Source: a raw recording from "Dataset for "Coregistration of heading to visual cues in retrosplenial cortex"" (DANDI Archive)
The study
The authors image calcium activity in posterior dysgranular retrosplenial cortex of awake, head-fixed mice inside a round, air-floated chamber with visual cues on its wall, and ask how this cortex aligns the sense of heading with visual landmarks.

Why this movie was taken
It is one of many recordings across mice, wall patterns and ways of changing heading; nobody chose it for what it shows, so it may be uneventful. Male mouse SKKS088 (Slc17a7-Cre, TITL-GCaMP6s) expresses GCaMP6s in excitatory neurons; brightening reports calcium rises from firing. A motor turns wall and floor around the mouse at about 20 degrees/s; the pattern of stars and bars repeats every 180 degrees. This is the first rotation block, lit according to the protocol. Full turns back to the starting heading end at 18.4, 36.5 and 54.8 s; cue positions were not recorded. One two-photon fluorescence panel, 150 frames, 0.4 s apart (each averages 4 raw frames), 0 to 59.6 s, an excerpt of a longer recording. Timing assumes 10 raw frames/s. Pixels 1.36 µm, field about 650 µm, cropped to the centre, lightly smoothed, fixed contrast. Sideways motion was corrected; focus shifts and bleaching were not. The picture may be rotated or mirrored.

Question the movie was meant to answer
Does the activity of individual neurons vary with heading relative to the wall cues as the chamber turns, and if so, how?

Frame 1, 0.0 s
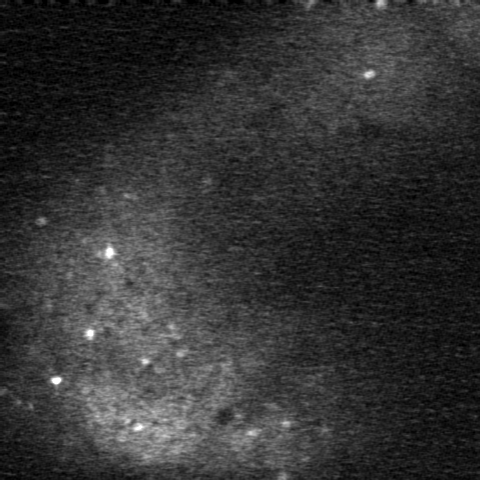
Excitatory neurons of the posterior dysgranular retrosplenial cortex lie here among a felt of dendrites and axons, all carrying GCaMP6s. When a neuron fires, calcium enters through voltage-gated channels and the sensor brightens, then fades over roughly a second or more, so brief bursts appear as slow swells. From other work, this region receives visual input and head-direction signals from the anterior thalamus, and is thought to anchor the sense of heading to landmarks. The turning chamber tests that link: a cell tuned to heading should fire once per turn of about 18 s, whereas one driven by the cue pattern, which repeats every 180 degrees, could fire twice, about 9 s apart.

At the start, only a few soma-sized spots, some 10 to 15 µm across, stand well above the neuropil glow, mostly in one bright patch of tissue; fainter cells lie among them. They may be firing or have just fired, but a single frame cannot separate activity from a cell that is always bright through high sensor expression or poor health. Most neurons are probably quiet and lost in the neuropil. The broad dim region need not be silent, since overlying vessels, uneven expression or tilt could darken it; the small dark round gap is probably a vessel in cross-section.

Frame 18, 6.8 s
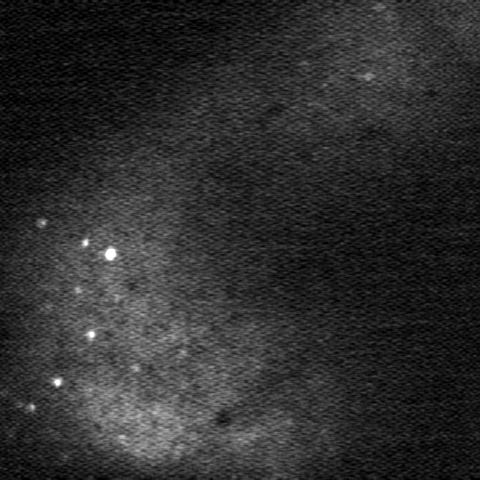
Different excitatory neurons fire one after another as the chamber makes roughly the first third of its turn. The lone bright cell in the distant patch fades by about 3 s. Two close neighbours in the main patch are bright by 1.2 s and a third, about 40 µm below them, by 2.4 s; all three decline from about 4 to 5 s and are nearly gone now. Close to the brightest soma, one cell glows from about 2 to 4 s, while another glows near 1.6 s and then fires strongly from 4 s. A small cell above the lower bright patch peaks near 5 s, as a cell touching one of the persistent somata lights weakly, and another cell below the brightest soma switches on by 5.2 s. Lasting a few seconds each, these swells probably reflect spike bursts smoothed by GCaMP6s.

Such staggering is what cells preferring different headings would produce, but one pass cannot exclude responses to rotation onset, arousal or movement. Heading cells should return near 19 to 24 s, cue-pattern cells also near 10 to 15 s. Three somata stay bright throughout, so they show little selectivity so far. The weaker glow across the whole field now may be a focus shift, so some final fading is uncertain.

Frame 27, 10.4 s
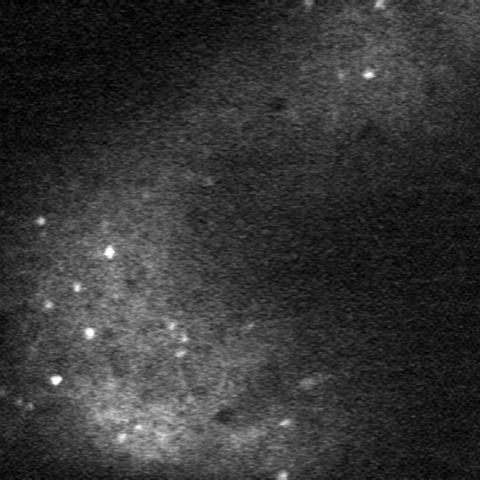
Excitatory neurons continue to take turns as the chamber passes the half-turn (about 9.2 s), and some now give the first hint of following the repeating cue pattern. The cell beside the brightest soma has nearly faded by 8.8 s as another below it reaches its peak; a neighbour flashes near 9.6 s and is gone by 10.4 s. The distant-patch neuron returns by 8.0 s and stays bright; it occupies the same place as the one that faded by 3 s.

At 10.4 s three clustered cells light up. Two are the close neighbours that fired from about 1 to 5 s. The third lies about 25 µm above them and was also dimly active until about 4 s, whereas the cell that joined from below at 2.4 s stays faint. A gap of roughly 9 s is what a 180-degree cue response would give, but one repeat could be chance.

About a quarter of the visible somata brighten in this same 0.4 s, while the brightest soma looks smaller, so a focus shift may contribute, as may arousal or movement. One of the three supposedly steady somata dims by 9.6 s and recovers, so it may not be steady after all.

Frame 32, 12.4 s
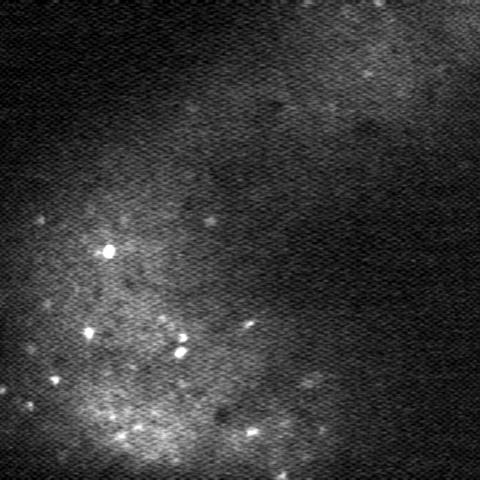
Two of the three clustered neurons fire strongly about 9 s after their first bout, strengthening the case that they follow the repeating cue pattern. Both brighten sharply by 10.8 s. The lower stays bright through 12.4 s while its neighbour begins to fade, so spiking probably outlasts the onset. The uppermost member is already declining by 11.2 s, so it joins only briefly.

Other neurons repeat at a similar interval. A cell almost touching the brightest soma peaks at 11.6 s after a swell near 2.4 s, and an elongated cell to the side of the pair strengthens again, having fired from about 1 to 5 s. The different neighbour of the brightest soma that fired most strongly from 4 to 7 s stays dark. Two passes still cannot exclude arousal or movement, which could activate the same group twice.

Elsewhere the distant-patch neuron and the cell below the brightest soma decline, and another near the round gap lights up at 12.4 s.

The brightest soma regains its size and the thin neurites vanish by 10.8 s, supporting a brief focus shift at 10.4 s, but such a shift would not explain the pair's sustained rise.

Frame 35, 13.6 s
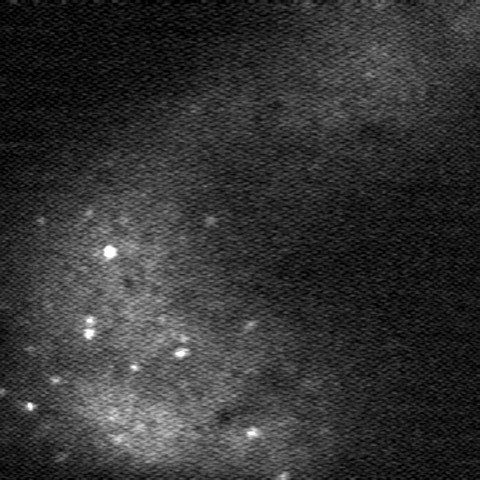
The active set of excitatory neurons is changing again as the chamber nears three quarters of a turn. The pair's upper cell has lost about half its signal by 13.6 s, while the lower is only beginning to dim. The upper cell's first bout fell by half near 5 s, roughly a half-turn (9.2 s) earlier, so the end of its bout as well as its onset fits the repeating cue pattern. GCaMP6s lags spiking, so firing probably stopped sooner than the glow suggests.

The elongated cell and the one almost touching the brightest soma also fade. Meanwhile a small cell between the pair and the lower bright patch rises from 12.8 s and peaks near 13.2 s, about 8 s after a bout near 5 s at the same place. Another switches on at 13.2 s touching a persistently bright soma, where a weaker swell appeared at 4.4 to 5.2 s. Both add to the group repeating after roughly half a turn. Near the tissue edge, one cell brightens while a close neighbour dims; such opposite changes favour separate firing over a uniform focus shift or general arousal.

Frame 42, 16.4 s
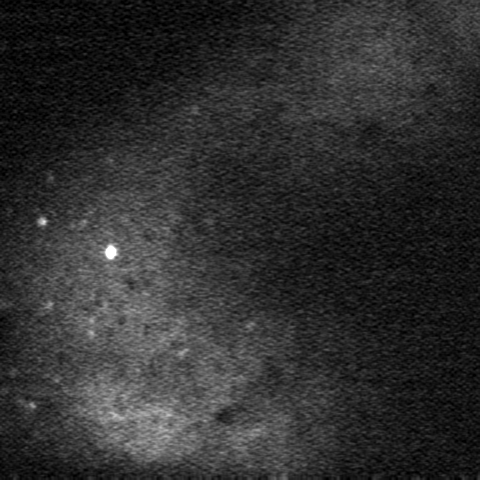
Most of the visible firing dies away as the chamber nears the end of its first turn, leaving the brightest soma nearly alone. The touching cells shine together until about 14.4 s, then fade in step. The pair's lower cell and the small cell beside the lower patch also decline, and the soma near the round gap is gone by 16.4 s. A gradual loss over about 2 s suits GCaMP6s decay after spiking stops, and the pair was similarly quiet about a half-turn earlier.

Yet so many cells fading together, as small dark spots in the neuropil become clearer, suggests the focal plane also drifted. At least one soma I called steady, the lower touching cell, is therefore either not steady or now out of focus.

Some change is local: a lower-patch cell flashes at 14.4 s, while one near the tissue edge brightens by 15.2 s and persists, so it is probably firing, unless drift brought it into focus.

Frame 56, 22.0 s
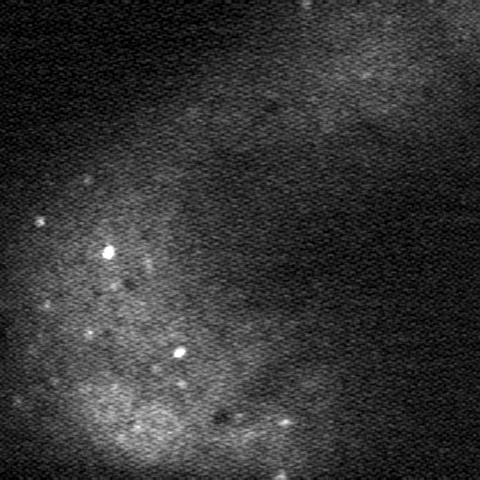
One excitatory neuron fires strongly early in the second turn, while focus drift probably hides part of its neighbours' activity. It is the pair's lower member by position: dark at 20.0 s, it reappears by 21.2 s and is bright at 22.0 s. Exact repetition every half-turn predicted a return near 19.6 s, so this bout looks one to two seconds late, and its partner stays dark. That weakens my case for strict cue locking, though poor focus could have hidden the onset.

The brightest soma weakens until 21.6 s and recovers in one step at 22.0 s, together with several other cells and the surrounding neuropil, which fits a movement of the tissue or a shared change in state. The lower pair member began its rise nearly a second before that step, and the tissue-edge soma also recovers from 20.4 s, so their rises probably include real firing.

A lower-patch cell fires separately, bright at 17.2 s and fading by 20.0 s. A soma beyond the round gap rises from 20.0 s; it lies nearly 50 µm from the cell that fired at 12.4 s, and was last bright near 10 s, so it returns after more than half a turn.

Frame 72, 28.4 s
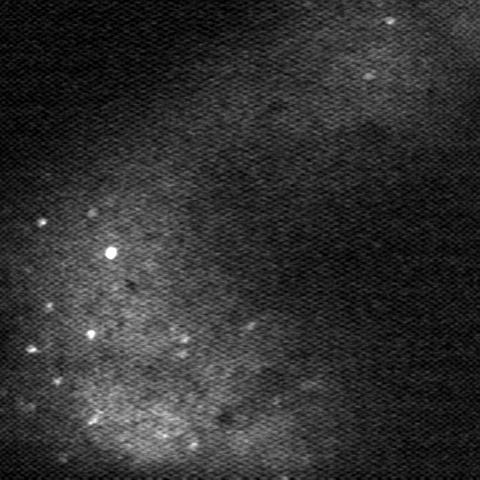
Excitatory neurons take turns again as the chamber passes the half-way point of its second turn (about 27.5 s). The pair's lower member stays bright until about 24.8 s, so spiking probably continues, then dims by 25.6 s without disappearing. The trio of 10.4 s then lights up together: the lower member recovers from 26.8 s, joined by its upper partner and the cell above, before all weaken by 28.4 s. Bouts starting near 1, 10, 21 and 27 s are too uneven for strict locking to the 180-degree pattern, and the upper partner missed the one at 21 s.

The persistent soma well below the brightest one, dark since about 17 s, comes back by 23.2 s and stays on, so it is not steady either. Two distant-patch neurons fire by 25.2 s. The lower occupies the same place as the cell that fired from 8 s, about 17 s earlier, close to one turn, so heading tuning is possible there; the upper had been dark until now.

Tissue-edge neurons peak separately, one from 24.0 s, another from 26.4 s, while the brightest soma stays nearly constant, so focus drift alone is unlikely.

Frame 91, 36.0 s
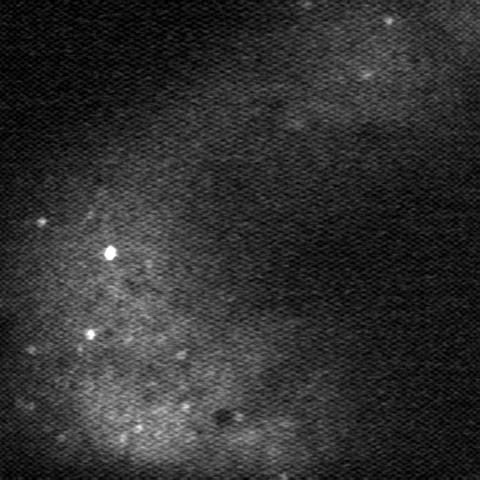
The brightest soma, until now the most dependable signal, fades almost to background and then flares back. It declines from about 29 s to a faint remnant at 33.6 to 34.8 s, then regains most of its signal in a single 0.4 s step at 35.2 s, together with the persistent soma below it, which had nearly gone by 30.8 s. A slow fall and fast return fit GCaMP6s after a pause in firing followed by renewed bursting. But many cells dim together by 30.8 s, and two cells about 110 µm apart return in the same step, so movement of the tissue or a shared change in state probably contributes. Either way, I was too ready to treat these somata as constant. The brightest was strong at 16.4 s, one turn before this dark period, so its fading does not track heading.

Meanwhile other neurons brighten: two in the distant patch, the upper by 32.0 s and the lower by about 33 s, then cells beside the round gap and in the lower patch, peaking between 34.0 and 35.2 s. Distant-patch activity returns 7 to 8 s after 25.2 s, so turn-length tuning loses support there.

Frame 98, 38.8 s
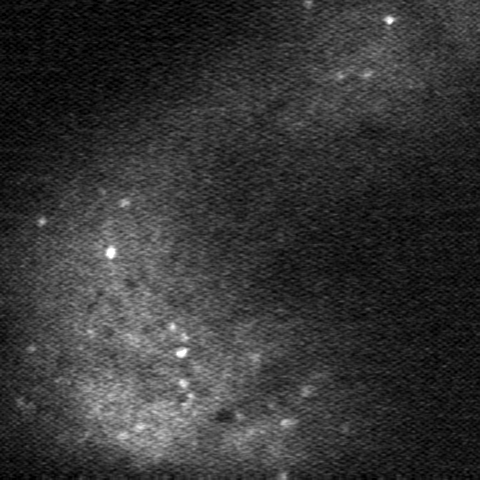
Excitatory neurons around the pair's site come on almost together 2.3 s into the third turn. The site is nearly blank at 38.4 s, yet by 38.8 s the pair's lower member is bright, with two weaker somata above it and two below. Strong bouts here near 1, 10, 21, 27 and now 39 s each fall from just before to about 3 s after a half-turn, but a weaker rise at 34.8 to 35.2 s came well over a second early. Looser coupling to the repeating cue pattern is still possible, though the window is becoming too wide to be convincing.

However, distant-patch cells, the tissue-edge soma and a cell beyond the round gap brighten in the same step, about a third of the visible somata in all, and the brightest soma recovers slightly. A focus shift, movement or arousal could therefore contribute, as at 10.4 s.

Before this, the persistent soma below the brightest fades from 36.4 s and is mostly gone by 37.6 s while the brightest dims more slowly. That suggests its own burst ended, although drift may sharpen the loss. A cell above the brightest soma appears by 37.6 s and stays on.

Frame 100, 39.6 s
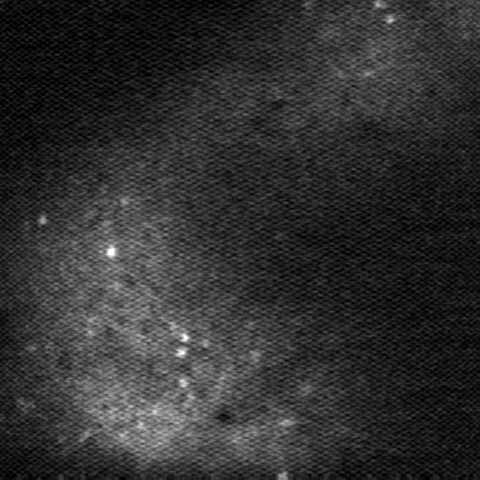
The pair's two neurons are now active together, while much of the wider brightening at 38.8 s fades. The upper partner rises by 39.2 s and stays bright as the lower cell, about 20 µm away, dims slightly; the uppermost cell is almost gone by 39.6 s. Opposite changes so close together favour separate spike bursts, although cells at different depths could also diverge in a focus shift.

The bright distant-patch soma loses much of its signal within 0.4 s, quicker than GCaMP6s usually decays, and several faint cells fade too, so part of the step at 38.8 s was probably a brief shift in focus. The cell above the brightest soma also fades, so it did not stay on as I said.

At 10.4 s the trio also came on during an apparent shift, then its upper member dropped out while the pair persisted. Movement or arousal may therefore trigger these bouts, which weakens the case for cue coupling.

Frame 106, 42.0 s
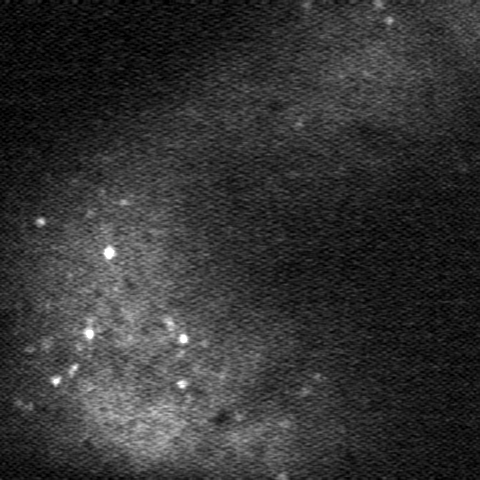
Excitatory neurons of the main patch hand activity on from cell to cell about a fifth to a third of the way into the third turn. The pair's lower cell fades out by 40.8 s while its upper partner stays bright, and the small cell below them rises from 40.0 s, peaking near 41 s. That cell also peaked near 3.4 s and, more weakly, at 22.0 s, intervals of about 19 s that come close to one turn. Heading coupling is therefore possible, but it also glowed at 32 to 35 s, which fits no such rule, and three weak to strong bouts are few.

The brightest soma declines until 41.2 s as the cell above it peaks near 40.4 s; that cell's dip at 39.6 s was therefore brief, perhaps a focus shift. Two cells near the patch edge strengthen by 41.6 s.

At 42.0 s the brightest soma flares with the persistent soma below it, as at 35.2 s, and the tissue-edge soma brightens too. Seven seconds is little more than a third of a turn, so refocusing, movement or arousal seems likelier than heading.

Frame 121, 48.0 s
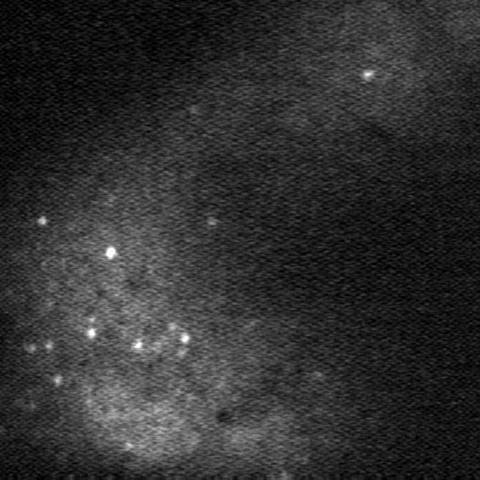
Excitatory neurons change over around the half-turn of this third turn (about 45.7 s). The small cell below the pair is nearly gone by 44.0 s, just as the pair's probable lower member returns for about 3 s, while its upper partner stays bright from 39.2 s. The lower cell's last bout began only 5 s earlier, a little over a quarter turn. Its onsets now range from nearly 2 s before to 3 s after each half-turn, so the looser cue coupling I proposed loses support.

A soma between the pair and the persistent soma appears at 44.8 s and is strong by 46.0 s, then decays. One touching the persistent soma joins by 46.0 s, and a distant-patch neuron rises over 44.8 to 47.2 s while others there fade. Such opposed, staggered changes favour separate spike bursts.

By 48.0 s many main-patch cells and the neuropil dim together but the distant-patch neuron persists; a shift in focus probably adds to calcium decay. The brightest soma stays on throughout, again showing little heading selectivity.

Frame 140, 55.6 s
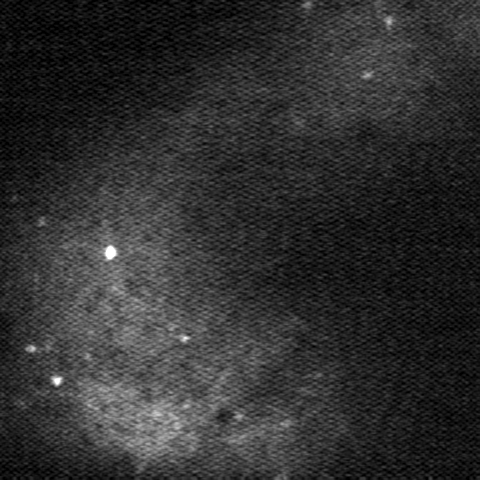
Excitatory neurons of the main patch fall almost silent late in the third turn, then several come back around its end at 54.8 s. The persistent soma loses most of its signal by 49.2 s; the cell between it and the pair, and the pair itself, are nearly gone by 52.0 s. The brightest soma dims, flares back at 50.8 s while most others stay dark, then fades again, so it probably fires bursts of its own.

Lulls beginning near 16.8 and 29 s also fell late in a turn, but the first ran several seconds into the next turn and the second had lifted before its turn ended, so their link to heading is weak. A cell beside the round gap brightens by 49.6 s and again near 54 s; its previous peak was at 34.0 s, so the two rises lie on either side of one turn.

At 55.2 to 55.6 s the brightest soma, a patch-margin cell, the pair's upper member and distant-patch neurons brighten almost together. The lower member of the pair stays dark. The upper cell's timing suits a half-turn repeat, but such shared onset again allows arousal, movement or refocusing.

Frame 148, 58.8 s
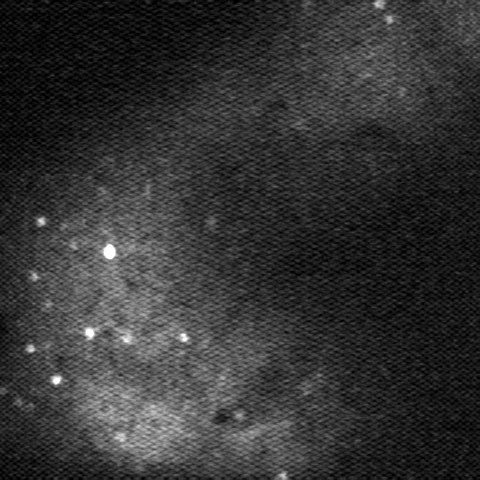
Many excitatory neurons brighten together about 3.6 s into the fourth turn, after a brief dip. The brightest soma weakens until about 57.6 s and recovers by 58.4 s, when the persistent soma and several edge cells come on; the margin soma and the pair's upper member also waver. A similar recovery ended at 22.0 s, also 3.6 s into a turn, but in the turn between, the comparable steps came 2.3 and 5.5 s in. The shared brightening is therefore not tied to one heading, and focus movement, locomotion or arousal could act on many cells at once.

Some cells go their own way. A soma between the pair and the persistent soma lights up only at 58.8 s; it lies about 17 µm from the one active there from 44.8 s, so it is a different neuron and almost its only strong bout is this one. One distant-patch neuron fades by 57.2 s and stays dim as another appears above it, favouring separate spike bursts.

So activity varies from cell to cell, but three turns with drifting focus do not establish heading tuning in any of them.

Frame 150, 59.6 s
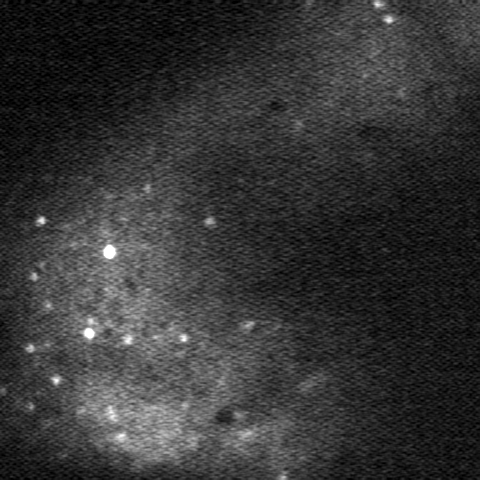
Neighbouring excitatory neurons of the main patch diverge about 4 to 5 s into the fourth turn, so the shared brightening at 58.4 s is giving way to changes in individual cells. The persistent soma holds its signal or gains slightly, and the small cell touching it appears by 59.2 s and strengthens. A lower-patch cell and an elongated cell beyond the pair rise too, while the margin soma and the cell beside the round gap weaken. The newly active soma between the pair and the persistent soma peaks at 59.2 s and slips back slightly.

Such opposite changes suggest separate spike bursts, although cells at different depths could also diverge if the tissue shifted.

The touching cell came on about 4 s after a half-turn at 13.2 s and now about 4 s after a full turn, and weakly 4.4 s into the first turn. Yet it was silent at that point of the second turn, and came on near the half-turn itself at 45.6 s. That mixed timing leaves cue coupling possible but unproven; testing it needs many more turns, with measured cue position and focus.

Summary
Excitatory neurons of posterior dysgranular retrosplenial cortex fire in bursts, and calcium entry during each burst lights GCaMP6s for about two to five seconds. From other work, thalamic head-direction signals drive retrosplenial cortex (PMC10932540), and some dysgranular cells in rats reverse their preferred direction between matching surroundings (PMC6055052). Here a sparse, changing set was active. A close pair, an elongated cell and several others fired near 1 to 5 s and again about 9 s later; the pair's later bouts were irregular. Many cells dimmed from about 17, 29 and 48 s, and groups brightened within 0.4 s steps near 10.4, 22.0, 35.2, 38.8, 42.0, 55.2 and 58.4 s. The brightest soma faded almost to background near 34.4 s and again near 41 s. Neighbours often changed in opposite directions, favouring separate bursts. Sustained cells also sat about 2 µm to one side when the field was bright, so tissue movement accompanies the shared changes.

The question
The movie answers this only partly. Individual activity clearly varies during rotation, but tuning to heading or wall cues is not shown. Across 60 bright somata, about as many repeated consistently from turn to turn, or half-turn to half-turn, as chance predicts, while a simulated heading cell scored as strongly consistent. During the first turn the population pattern was most alike about 9.2 s apart, as cue coupling would give (correlation about 0.2, weaker once the shared signal is removed), but this was absent afterwards. Frames at nearly the same heading, 42.0 and 59.6 s, also have different cells on. Three turns, and changes in behaviour or depth, could hide real tuning.

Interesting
First, the half-turn repeat appeared only in the first turn. Cells may follow the cues at rotation onset and then lose them, or arousal may have activated the same group twice. Confidence is low. Repeating rotation onsets from different starting headings, with many turns, would separate these.

Second, the shared brightening need not come from rotation: in another recording of this mouse, similar steps continued while the recorded heading stayed constant. It could reflect arousal, movement or depth shifts; running can produce false calcium changes this way (PMC7318612). I am moderately sure that heading alone is not the cause. A calcium-independent red marker, with pupil and locomotion tracking, would test it.

Third, the pair, about 22 µm apart, changed partnership: together near 11 s, the lower alone at 21 to 25 s, the upper alone at 41 to 43 s, both near 45 s, then the upper alone after 55 s. They may share one input but differ in another. I am fairly sure they diverged and unsure why. Volumetric imaging with trial-to-trial correlations, then paired recordings for connectivity, could test this.

